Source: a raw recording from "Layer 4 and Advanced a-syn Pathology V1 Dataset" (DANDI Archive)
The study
Alpha-synuclein preformed fibrils, which seed Lewy-like aggregates, were injected into mouse primary visual cortex (V1), and neuronal calcium was imaged there in vivo, in layer 4 at 3-6 months and in other mice at a more advanced stage.

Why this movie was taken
It is one of many runs collected to follow V1 activity; nobody chose it for what it shows. Live Scnn1a-Cre:GCaMP8s mouse 1302, 6 months after injection; whether it received fibrils or was a control is not stated. The run is labelled DG, read as drifting gratings; stimulus times are not stored. Two-photon imaging of GCaMP8s, targeted mainly to layer 4 excitatory neurons, brighter when they fire; it does not label aggregates. Left: fluorescence, fixed contrast. Right: dF/F of the same field against each pixel's 30th percentile in this clip, 0% (black) to +100% (white); fine speckle is noise, embossed edges are tissue motion. Excerpt of raw frames 207-806 of 1500, recorded at 10 Hz, 4 averaged per movie frame (0.4 s each), 0-59.6 s. Frames were rigidly aligned and smoothed; bleaching is uncorrected. Scale not recorded; the picture may be rotated or mirrored.

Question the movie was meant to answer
Which labelled cells change in fluorescence during the visual stimulation run, when, and are the changes shared between cells or separate?

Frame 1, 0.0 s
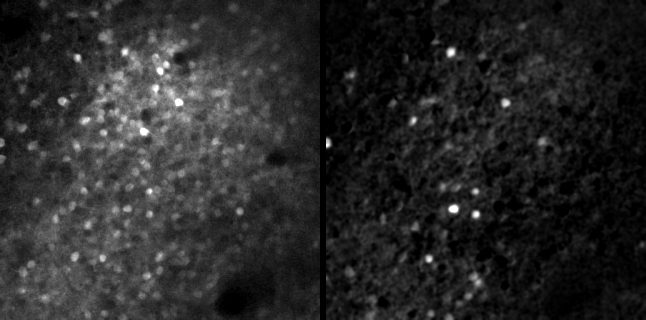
This is a patch of living mouse V1 in which Scnn1a-Cre directs GCaMP8s mainly to layer 4 excitatory neurons. These cells receive visual input from the thalamus and pass it on, largely to layer 2/3. When one spikes, calcium enters through voltage-gated channels and binds GCaMP8s; the rise is fast, while the slower decay blends closely spaced spikes. In mouse V1 generally, excitatory neurons prefer particular grating orientations, with preferences intermixed among neighbours, so a drifting grating should recruit a scattered subset. Alpha-synuclein aggregates could disturb that recruitment, but this animal's treatment is not stated and aggregates are unlabelled.

The clip opens partway through the run with the population sparsely active. Roughly a dozen somata stand well above their own baselines, including a loose group in the lower-middle field, while most labelled neurons stay near theirs. Resting brightness is a poor guide to firing: some of the brightest somata show little dF/F, whereas the strongest responder is only moderately bright, probably because expression and resting calcium differ between cells. Between the somata, labelled neuropil gives a diffuse haze with only weak dF/F. The large dark gaps are probably blood vessels. One frame cannot show whether the active cells share a stimulus or fire independently.

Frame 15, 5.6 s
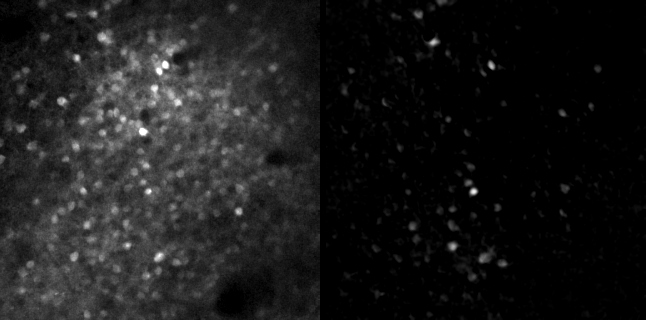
Activity has passed from one sparse set of neurons to another, with each cell rising and fading on its own schedule. The strongest early responder, in the lower-middle field, stays high to 1.2 s, then declines over the next few seconds. That is longer than GCaMP8s usually takes to decay after a single spike, so it probably kept firing at a falling rate. A neighbour just above it, active at the start, fades by 1.6 s, then strengthens again and holds a plateau over 3.6-5.2 s. Beside the upper vessel, two adjacent somata brighten in sequence: the one nearer the vessel rises by 0.8 s and peaks near 2.4 s, while its neighbour starts at 2.0 s and peaks at 3.6 s. Near the upper-left edge another soma jumps from background at 2.0 s and peaks at 2.8 s. Such staggering fits differently tuned or independently driven neighbours better than one common burst, though without stimulus times a change of grating cannot be confirmed.

By 5.6 s the neuropil has dropped across the field, most of it within 0.8 s. Steady labelled somata keep their contrast, so less shared input is a likelier cause than a focal shift. Crescent edges on many somata do show slight sideways movement, which makes the weakest signals unsafe.

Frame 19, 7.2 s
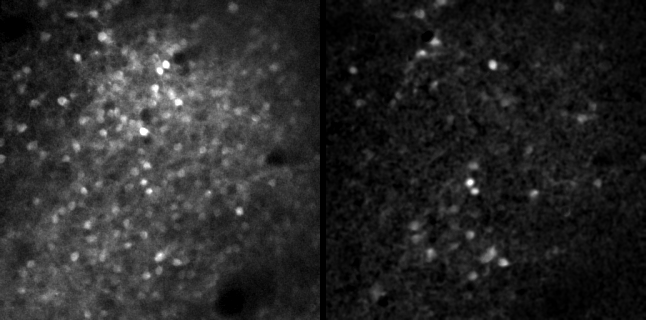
Three neighbouring neurons near the centre of the field are now active together but with different time courses. The lowest was already high at 5.6 s, peaks at 6.4 s and softens by 7.2 s. The other two step up together at 6.4 s and then diverge: the uppermost jumps from near background and is fading by 7.2 s, while the one between them climbs on to a strong signal at 6.8-7.2 s. A more isolated neuron beside them brightens steadily from 6.4 s. Nearby layer 4 cells could share thalamic or recurrent drive that starts them together, with each cell's own input setting how long it fires.

The neuropil drop was transient: its signal returns patchily from 6.0 s. In the lower field, one active soma fades while others appear at 6.4 s, in the same step as the two central cells. The steady labelled somata do not sharpen as the haze returns, so renewed shared input explains it better than refocusing. Slight sideways movement between 6.0 and 6.4 s may still have altered some of the weaker, edged signals. The central climb, continuing after 6.4 s at a stable position, is best explained by spiking.

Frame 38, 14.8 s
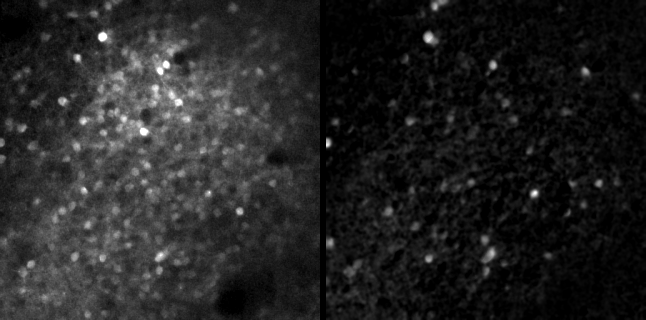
Several widely separated neurons now share an activity episode, the clearest common timing so far. One cell below the upper vessel and another farther right jump from background to above 50% dF/F in the same step at 9.2 s, as the neuropil signal rises; a third in the lower left begins then and is high by 9.6 s. The active neuron beside the vessel strengthens over the same interval. All four remain high at 11.2 s and weaken from about 12 s. By 13.6 s the first two are nearly back to background, while the lower-left cell and the vessel-side neuron still hold part of their signal. A common grating preference could recruit such a scattered set, although a behavioural-state change could too; one episode cannot separate these explanations.

Other neurons keep different schedules. The central trio has largely faded by 9.6 s. A left-side neuron joins only at 11.2-11.6 s. The isolated neuron near the centre is strong at 8.4 s, weaker around 12 s, then strong again at 13.6-14.8 s, suggesting renewed firing. A bright upper-left neuron begins rising by 12.4 s, stays at the display ceiling over 12.8-13.6 s and is declining at 14.8 s. Its location had a movement edge earlier, but the large rise in the soma itself favours a calcium response.

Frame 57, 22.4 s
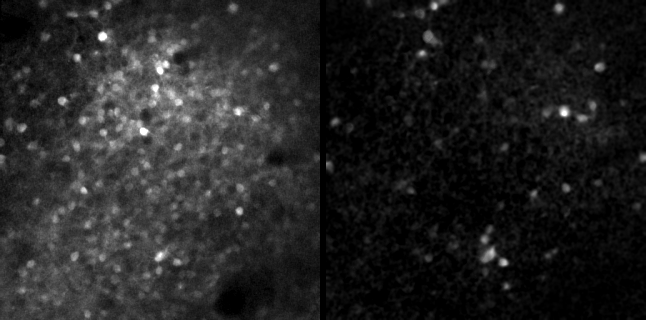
Layer 4 passes through a lull, and then many cells restart almost together. By 17.2 s nearly all somata active at 14.8 s have faded, and at 17.6-18.0 s hardly any neuron stands out, so their firing probably slowed together. Between 18.0 and 18.8 s the neuropil signal returns across the field and about ten scattered somata step up with it. The isolated neuron near the centre reaches about 80% dF/F, the elongated signal in the lower-middle group about 50%, and cells near the upper edge, on the right and on the left join them. Most then fade over one to two seconds; the isolated neuron is back to 30-45% from 20.0 s, while a neighbour on its right and the elongated signal persist. This is the most synchronous onset so far. It fits input shared across the field, from the stimulus or from arousal, rather than neighbour-to-neighbour spread. Slight movement accompanies the step, but the steady labelled somata barely change contrast.

A second recruitment peaks at 22.4 s. A soma in the upper right jumps from about 40% at 22.0 s to the strongest response in the field, with weaker signals in cells flanking it, while another neuron nearer the edge climbs from 21.2 s. In the lower-middle group, a soma beside the elongated signal brightens by 21.6 s and peaks at 22.0 s. The upper-left cell's lopsided return remains uncertain because of its edged outline.

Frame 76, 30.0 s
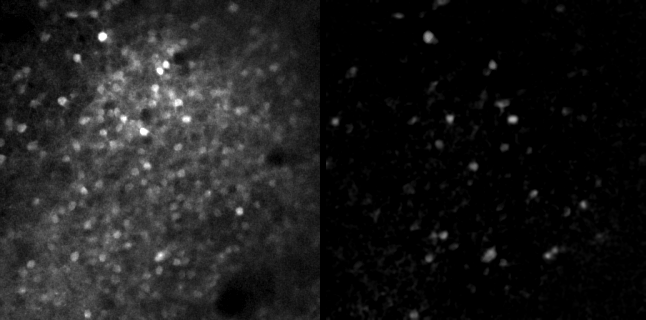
The upper-left neuron enters a prolonged active episode as the upper-right burst dies away. An elongated body near the upper edge and thin branches beside it flare by 23.6 s, while the soma is at the display ceiling by 24.8 s, remains strong through 28.8 s and weakens by 30.0 s. The branches may be dendrites of this or a neighbouring cell. A sustained round-soma signal makes calcium activity a better explanation than movement for this cell's return at 22.4 s.

Other sets are recruited in steps. At 24.8 s several scattered somata brighten in one frame with the rising neuropil, among them two central cells and a pair in the lower right. That pair fades by 26.4 s and returns together at 28.8-29.2 s, about 4 s later, so it probably shares a recurring drive. Below the upper vessel, the neuron nearest the vessel rises by 26.0 s and peaks from 27.2 s; two others strengthen at 27.2 and 27.6 s. Their overlapping but staggered responses suggest partly shared drive. In the lower-middle group, one soma peaks near 25 s and fades, leaving the elongated signal active.

Neuropil dips field-wide at 26.4 and 30.0 s while active somata persist, so the dips are not a general silencing. Steady labelled somata keep nearly the same contrast, which favours reduced shared input over a focal shift.

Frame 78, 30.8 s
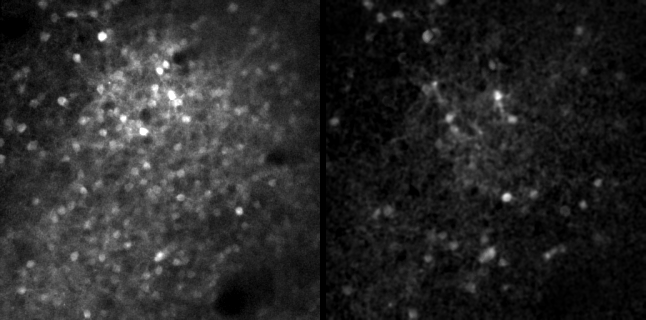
Layer 4 makes an abrupt switch between 30.4 and 30.8 s: a few neurons light up as the neuropil signal returns across the field. One soma below the upper vessel goes from near background to almost 90% dF/F, with a short process, probably its dendrite, running toward an already active neighbour. A soma near the centre rises just as sharply, to nearly 80%. Rise within one 0.4 s frame fits a brief spike burst, since GCaMP8s responds quickly.

Thin branches to the left of these cells brighten too, and the haze is strongest around them, so local dendrites and axons may be carrying shared input. There is little sign of cells switching off in exchange: a central soma visible at 30.4 s is swamped by the risen haze rather than dimming outright, and the upper-left neuron hardly changes. The steady labelled somata hold their position and contrast through the step, so a burst of shared activity explains it better than a focal shift, although a small shift could still have brought some branches into view. The elongated signal in the lower-middle group persists, so the change did not reset every cell.

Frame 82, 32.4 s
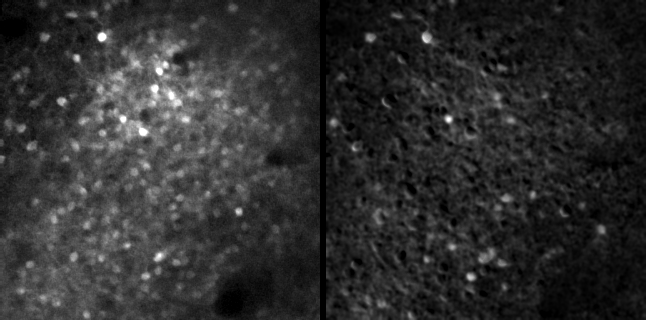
The burst below the upper vessel winds down slowly while one of its neighbours, the soma near the fading branches, keeps a strong calcium signal. The vessel-side responder falls from almost 90% dF/F at 30.8 s to 56% by 31.6 s and still holds about half at 32.4 s, part of it now haze, so it may have added a few later spikes. The soma near the centre that rose with it falls faster, to about a third by 31.6 s, as after a short burst. The neighbour instead sharpens by 31.2 s and stays compact and bright to 32.4 s, so it probably kept spiking. The thin branches largely disappear by 31.6 s, probably as local activity ended.

In the lower-middle group, a soma strengthens over 32.0-32.4 s as the long-lasting elongated signal weakens slightly. The field-wide rise at 32.0 s comes with dark spots, many of them labelled somata that did not brighten with the haze around them. Their contrast does not drop, so this looks like shared neuropil input without a population burst. At 32.4 s crescent-edged somata show a real sideways shift, though much less than a cell's width. The upper-left neuron's lopsided return, and a new signal near the lower right, remain uncertain for that reason.

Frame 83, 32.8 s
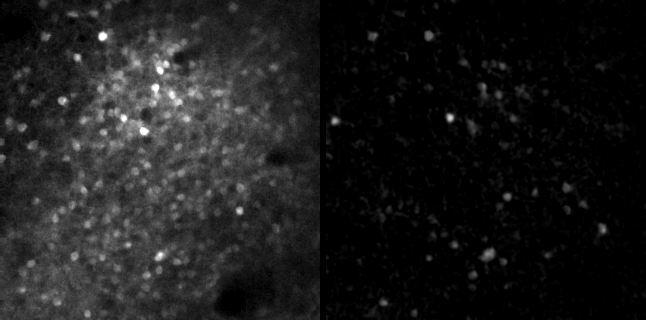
The neuropil signal collapses across the field within 0.4 s, while a scattered set of layer 4 neurons keeps its calcium elevated, so this is not a general silencing. The crescent-edged somata vanish in the same step because the tissue slides back by a fraction of a cell width. That small shift cannot empty the haze, and the steady labelled somata lose only a few percent of their contrast, so a loss of shared input is the likelier cause of the drop. The dark spots go too, as expected if they were inactive somata standing out against a bright neuropil.

With the edges gone, the surviving signals are easier to trust. The soma that outlasted the burst below the upper vessel is still the strongest, consistent with continued spiking. The lower-right signal and the upper-left neuron, both uncertain at 32.4 s, now fill round somata, which favours real calcium elevation in each. In the lower-middle group, the elongated signal is again prominent while its recently brightened neighbour drops by about two thirds. That is more than the haze it lost, so its rise was brief or partly movement.

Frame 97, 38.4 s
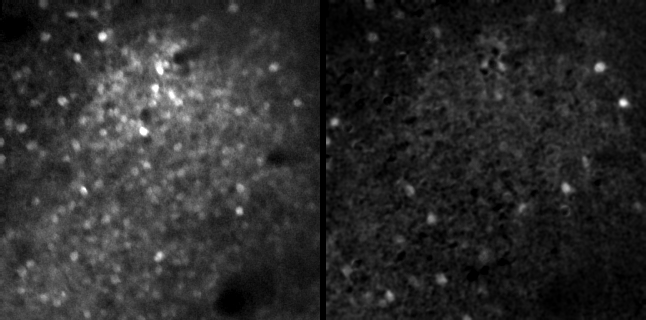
Layer 4 activity passes to a few strongly active neurons, and two in the upper right respond in sequence. One climbs from faint to bright by 33.6 s, holds a strong signal through 36.4 s, then weakens; its neighbour nearer the edge appears only by 37.6 s and is the brighter of the two at 38.4 s. A plateau of about 3 s suggests repeated spiking rather than decay from one burst, and the delayed partner fits different tuning or separate drive. A soma lower on that side stays elevated throughout, while another left of the lower-middle group peaks over 36.4-37.6 s.

Meanwhile the soma below the upper vessel fades by 34.8 s, ending its prolonged episode, and the elongated lower-middle signal dwindles. Neuropil signal recovers unevenly from 35.6 s, with a dip at 36.8 s, which could reflect returning shared input. By 37.6-38.4 s distorted somata near the vessel show that the tissue has moved slightly, so weak changes there are unsafe. Dark spots elsewhere lie mostly on labelled somata that did not brighten with the haze, so neuropil input rises without wider recruitment of cell bodies.

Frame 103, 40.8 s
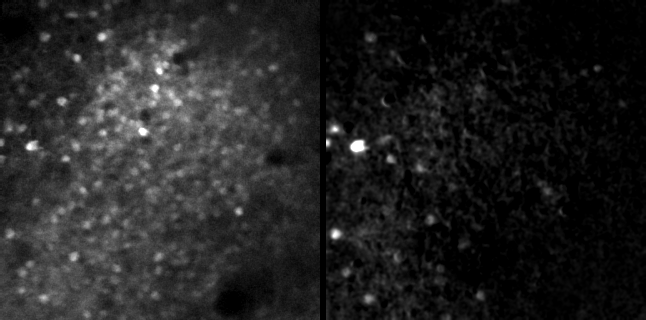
Strong activity moves from the upper-right pair to neurons along the left side of the field, where cells fire in a staggered local sequence. The upper-right pair declines from 38.8 s and is nearly at baseline by 40.8 s. A soma at the left edge and two in the lower left rise at 38.8 s and are high to 40.0 s. One lower-left cell drops sharply at 40.4 s, the other by 40.8 s, and the edge soma only partway. A neuron near the edge soma jumps at 39.6 s with a thin process, probably its dendrite, then decays over about a second, as after a short burst. The cell between these two only begins rising strongly at 39.6 s and is at the display ceiling by 40.4-40.8 s, so it probably keeps spiking. Two further cells along the edge brighten last, at 40.4-40.8 s. Shared local drive with different timing could explain this.

Embossed edges across the field at 39.6-40.8 s indicate movement, and the steady labelled somata lose some contrast, so a slight focal shift is likely here. The neuropil haze outlasts the rest around the active left-side cells and falls deepest on the right. That unevenness may come from the shift, but it also fits input that had become regional.

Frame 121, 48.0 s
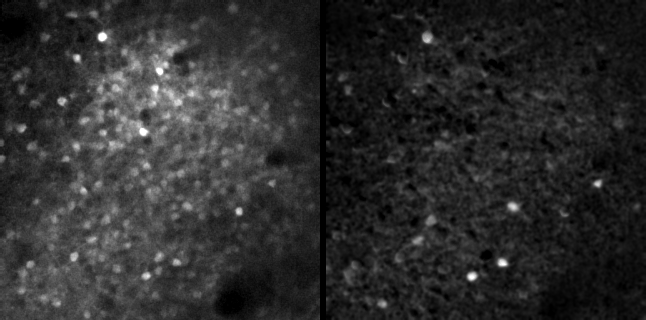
Layer 4 activity shifts from the left-edge neurons to a scattered set in the lower half of the field, and the upper-left neuron fires again. The left-side cell that had sat at the display ceiling is already fading at 42.0 s. Two edge somata hold high calcium through 43.2 s, then one drops to near baseline and the other dims by 44.4 s, so the local episode ends cell by cell.

By 44.4 s the upper-left neuron, one lower-left soma and one lower-middle soma have risen; the lower-left cell fades by 45.6 s and the upper-left cell declines more slowly. The lower-middle cell stays high. At 46.0 s three more step up in the same 0.4 s frame, an adjacent soma and two cells farther right, and all three pass 75% dF/F by 46.4 s. Two of them had been at background until then. All four remain bright at 48.0 s, suggesting repeated spiking. A common onset across separated cells points to shared drive, perhaps a common grating preference.

Neuropil signal, near zero at 45.6 s, returns in the step that recruits these cells, dips at 46.8 s and is widespread by 48.0 s. Small movements leave edges on other somata, but steady somata do not blur or dim enough to explain the swing, so shared input probably contributes to both.

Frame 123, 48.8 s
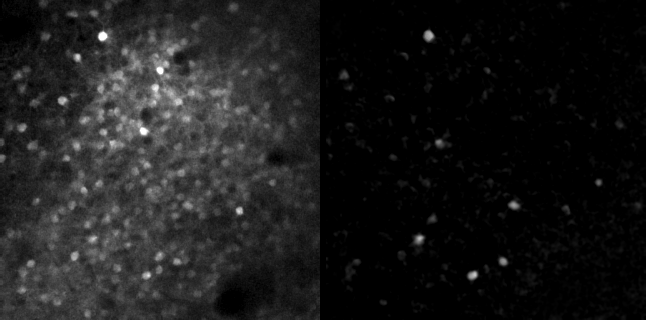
Layer 4 keeps its lower-field set active while two more neurons join, even as the diffuse neuropil signal disappears. A soma to the left of the lower-middle group rises from background at 47.6 s, is bright at 48.4 s and still holds most of its signal at 48.8 s as the haze clears, with short projections that may be the bases of its dendrites. A second soma, left of centre, emerges from a vague patch at 48.0 s, peaks at 48.4 s and is clearly dimmer by 48.8 s, more like a brief burst. Their similar onset allows shared input, though they then diverge.

Of the four earlier responders, the rightmost fades most, while the lower-middle soma stays the strongest; the upper-left neuron also persists and now fills its soma.

Neuropil signal weakens at 48.4 s, then collapses field-wide by 48.8 s. The crescent edges go with it as the tissue slides back by less than a cell width, but the steady labelled somata keep their contrast through the collapse. Reduced shared input is therefore the likelier cause. Losing that haze accounts for part of the somatic dimming, though not for the rightmost cell's, which had begun earlier.

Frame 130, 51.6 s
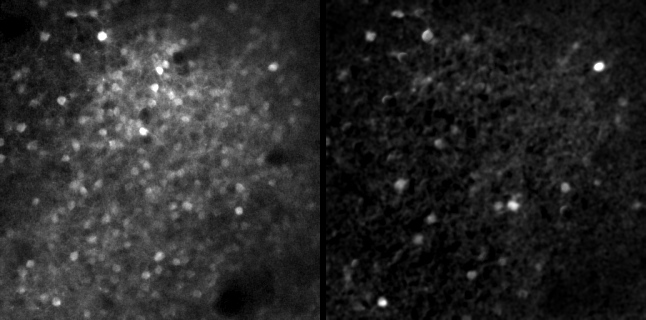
Layer 4 hands its strongest activity from the lower-field set to separate neurons at opposite sides of the field. The lower-middle soma and one of the two cells to its right are brightest at 49.6 s. By 50.4 s the lower-middle soma is dimming, and it weakens further by 51.6 s, while the cell to its right stays bright, so these earlier partners have now diverged.

An upper-right neuron, at background at 49.6 s, is visible from 50.0 s and near the display ceiling from 50.8 to 51.6 s, so it probably keeps spiking. It steps up at 50.8 s together with a left-side soma, a neuron near the upper-left corner and one near the lower-left corner, which becomes intense only at 51.6 s. Two cells flanking the persistent responder strengthen more weakly. The common step across distant cells suggests partly shared drive, but the different slopes and peaks argue against one common burst.

Neuropil rises at 49.6 s, collapses by 50.4 s and returns by 51.6 s. Embossed edges at 50.8-51.2 s show slight movement, yet steady labelled somata keep their contrast throughout, so changing shared input is the likelier source. The compact new somata brighten far more than the surrounding haze.

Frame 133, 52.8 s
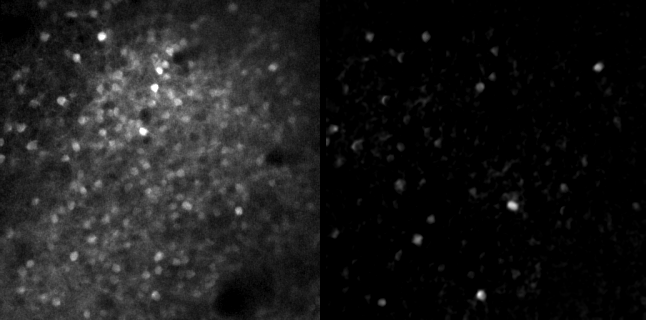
Layer 4 retires two of its strongest neurons within about a second and recruits others. The lower-left corner neuron, intense at 51.6-52.0 s, drops sharply by 52.4 s and is weak at 52.8 s, so it fired a short burst. The upper-right neuron holds until 52.0 s and declines more gradually, while the persistent lower-field responder stays bright as its left-hand neighbour fades.

A soma near the lower edge jumps from near background at 52.0 s to over 90% dF/F at 52.4 s and is only slightly lower at 52.8 s. A rise that fast fits a spike burst, and a lower-left cell also brightens. Three somata beside and below the upper vessel appear together at 52.4 s, which could reflect shared drive. However, movement edges were present there at 52.0 s, so part of their onset may be displacement. The lowest of the three remains compact at 52.8 s, the best case for real calcium entry.

Neuropil signal peaks at 52.0 s and collapses again by 52.8 s. The steady labelled somata change contrast by only a few percent, so falling shared input explains this better than focus, and the lower-edge soma stays bright against the drop.

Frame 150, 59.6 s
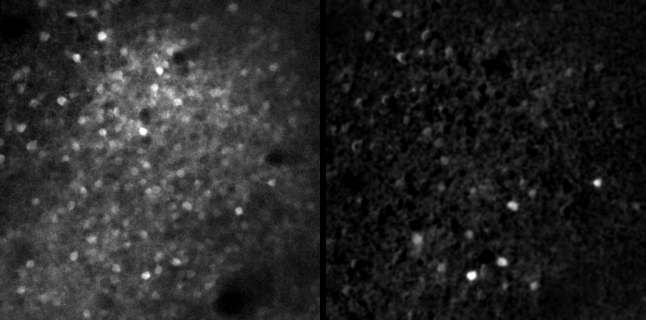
Layer 4 passes through another quiet spell, then recruits a new sparse set in the lower field. The lower-edge soma is already weak by 53.6 s, consistent with a brief burst, while a left-edge soma is bright at 54.0 s but gone by 55.2 s. The persistent lower-field responder sags to 55.2 s, then recovers and holds through 59.6 s, so renewed spiking is likely. The upper-right neuron fades after 57.6 s.

A lower-left soma leads the recovery, climbing from 55.6 s to about 90% dF/F at 56.4 s and staying compact as the haze clears. The elongated body near the upper-left edge flares at 56.4 s and again at 57.6 s. A lower-middle soma, at background at 56.0 s, is intense by 56.8-57.2 s and stays so, suggesting repeated spiking. At 57.6 s its neighbour to the right and a right-side neuron step up from near background together, partly fade, and are strong together again at 59.6 s. Such paired timing suggests shared drive for these two, while the other cells keep separate schedules.

Neuropil surges at 56.0, 57.6 and 59.6 s, with dark spots mainly where labelled somata did not join. Steady somata keep their contrast, so shared input is the likelier source; crescent edges mark only small movement.

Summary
GCaMP8s reports spike-driven calcium entry in V1 neurons, mainly layer 4 excitatory cells that receive thalamic input. Only a small, changing fraction stood well above baseline: of 70 responsive somata, typically four and at most eleven exceeded their surroundings by 40% dF/F at once. A central trio overlapped at 6.4-7.2 s, and a dispersed set shared an episode from 9.2 s. After a near-silent moment around 17.6 s, about ten scattered cells restarted within 0.8 s, the most synchronous onset of the clip. The upper-left neuron had a long episode at about 24-29 s, and a soma below the upper vessel burst at 30.8 s. Activity then moved from the upper-right pair (33.6-38.4 s) to left-side cells (38.8-43.2 s) and a lower-field set (46.0-48.0 s). Some responses decayed within about a second, as after short bursts; others lasted several seconds, probably with repeated spiking.

Beneath these events the neuropil signal swung field-wide by tens of percent, and its strongest faster rhythm had a 4 s period. Steady somata kept their contrast to within a few percent, whereas defocus or a change in gain should alter it, so most of the swing is probably shared neuropil activity. Movement is real but small, worst at 39.6-41.2 s.

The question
The movie answers partly. It shows which cells change and when, most securely where compact somata brighten well above the haze. Changes are both separate and shared. Most cells keep their own time course, and neighbours are barely more alike than distant cells, yet onsets cluster more than chance, notably at 9.2, 18.4-18.8, 24.8, 46.0 and 57.6 s. The neuropil is shared by the whole field. Its 4 s rhythm also appears in another grating run from this mouse and in grating runs from two other mice, but is not significant in this mouse's spontaneous run, so it probably follows the stimulus cycle. In mouse layer 2/3, neuropil responses to moving gratings are more reliable than those of neighbouring somata and fluctuate coherently over at least 200 µm [PMC5519560]. Somatic onsets were not clearly locked to this rhythm, as expected if each grating drives a different subset. Without stimulus times, tuning cannot be established, and the movie cannot reveal any effect of alpha-synuclein.

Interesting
Four lower-field and right-side neurons are bright together at 48.0 and 59.6 s. Three of them step up in one frame at 46.0 s; two step up together again at 57.6 s, 11.6 s later and close to three 4 s cycles, while the third had stayed active and the lower-middle cell rose by 56.8 s. Across the clip they behave more like two correlated pairs than one ensemble. A lower-right pair likewise repeats at 24.8-25.2 and 28.8-29.2 s. Repeated gratings or recurrent links could explain both. The repeats are clear but their cause is not; stimulus-aligned trials, with correlations after removing stimulus and running effects, would test it.

The elongated lower-middle signal, active from about 3 to 38 s with gaps, falls to about half its earlier brightness after 39 s and recovers only partly. It fell before the lower-field set became active, so suppression by that set is unlikely. The end of a long active period or a local focal shift could explain it; focus tracking would decide.

Several somata, including one beside the dark central gap, stay bright with no more than about 20% dF/F. They could be high expressors, steadily active cells whose baseline hides their firing, or stressed cells. The steadiness is fairly certain, its meaning is not. Cell-attached recording, nuclear-exclusion checks and registered aggregate histology would separate these.

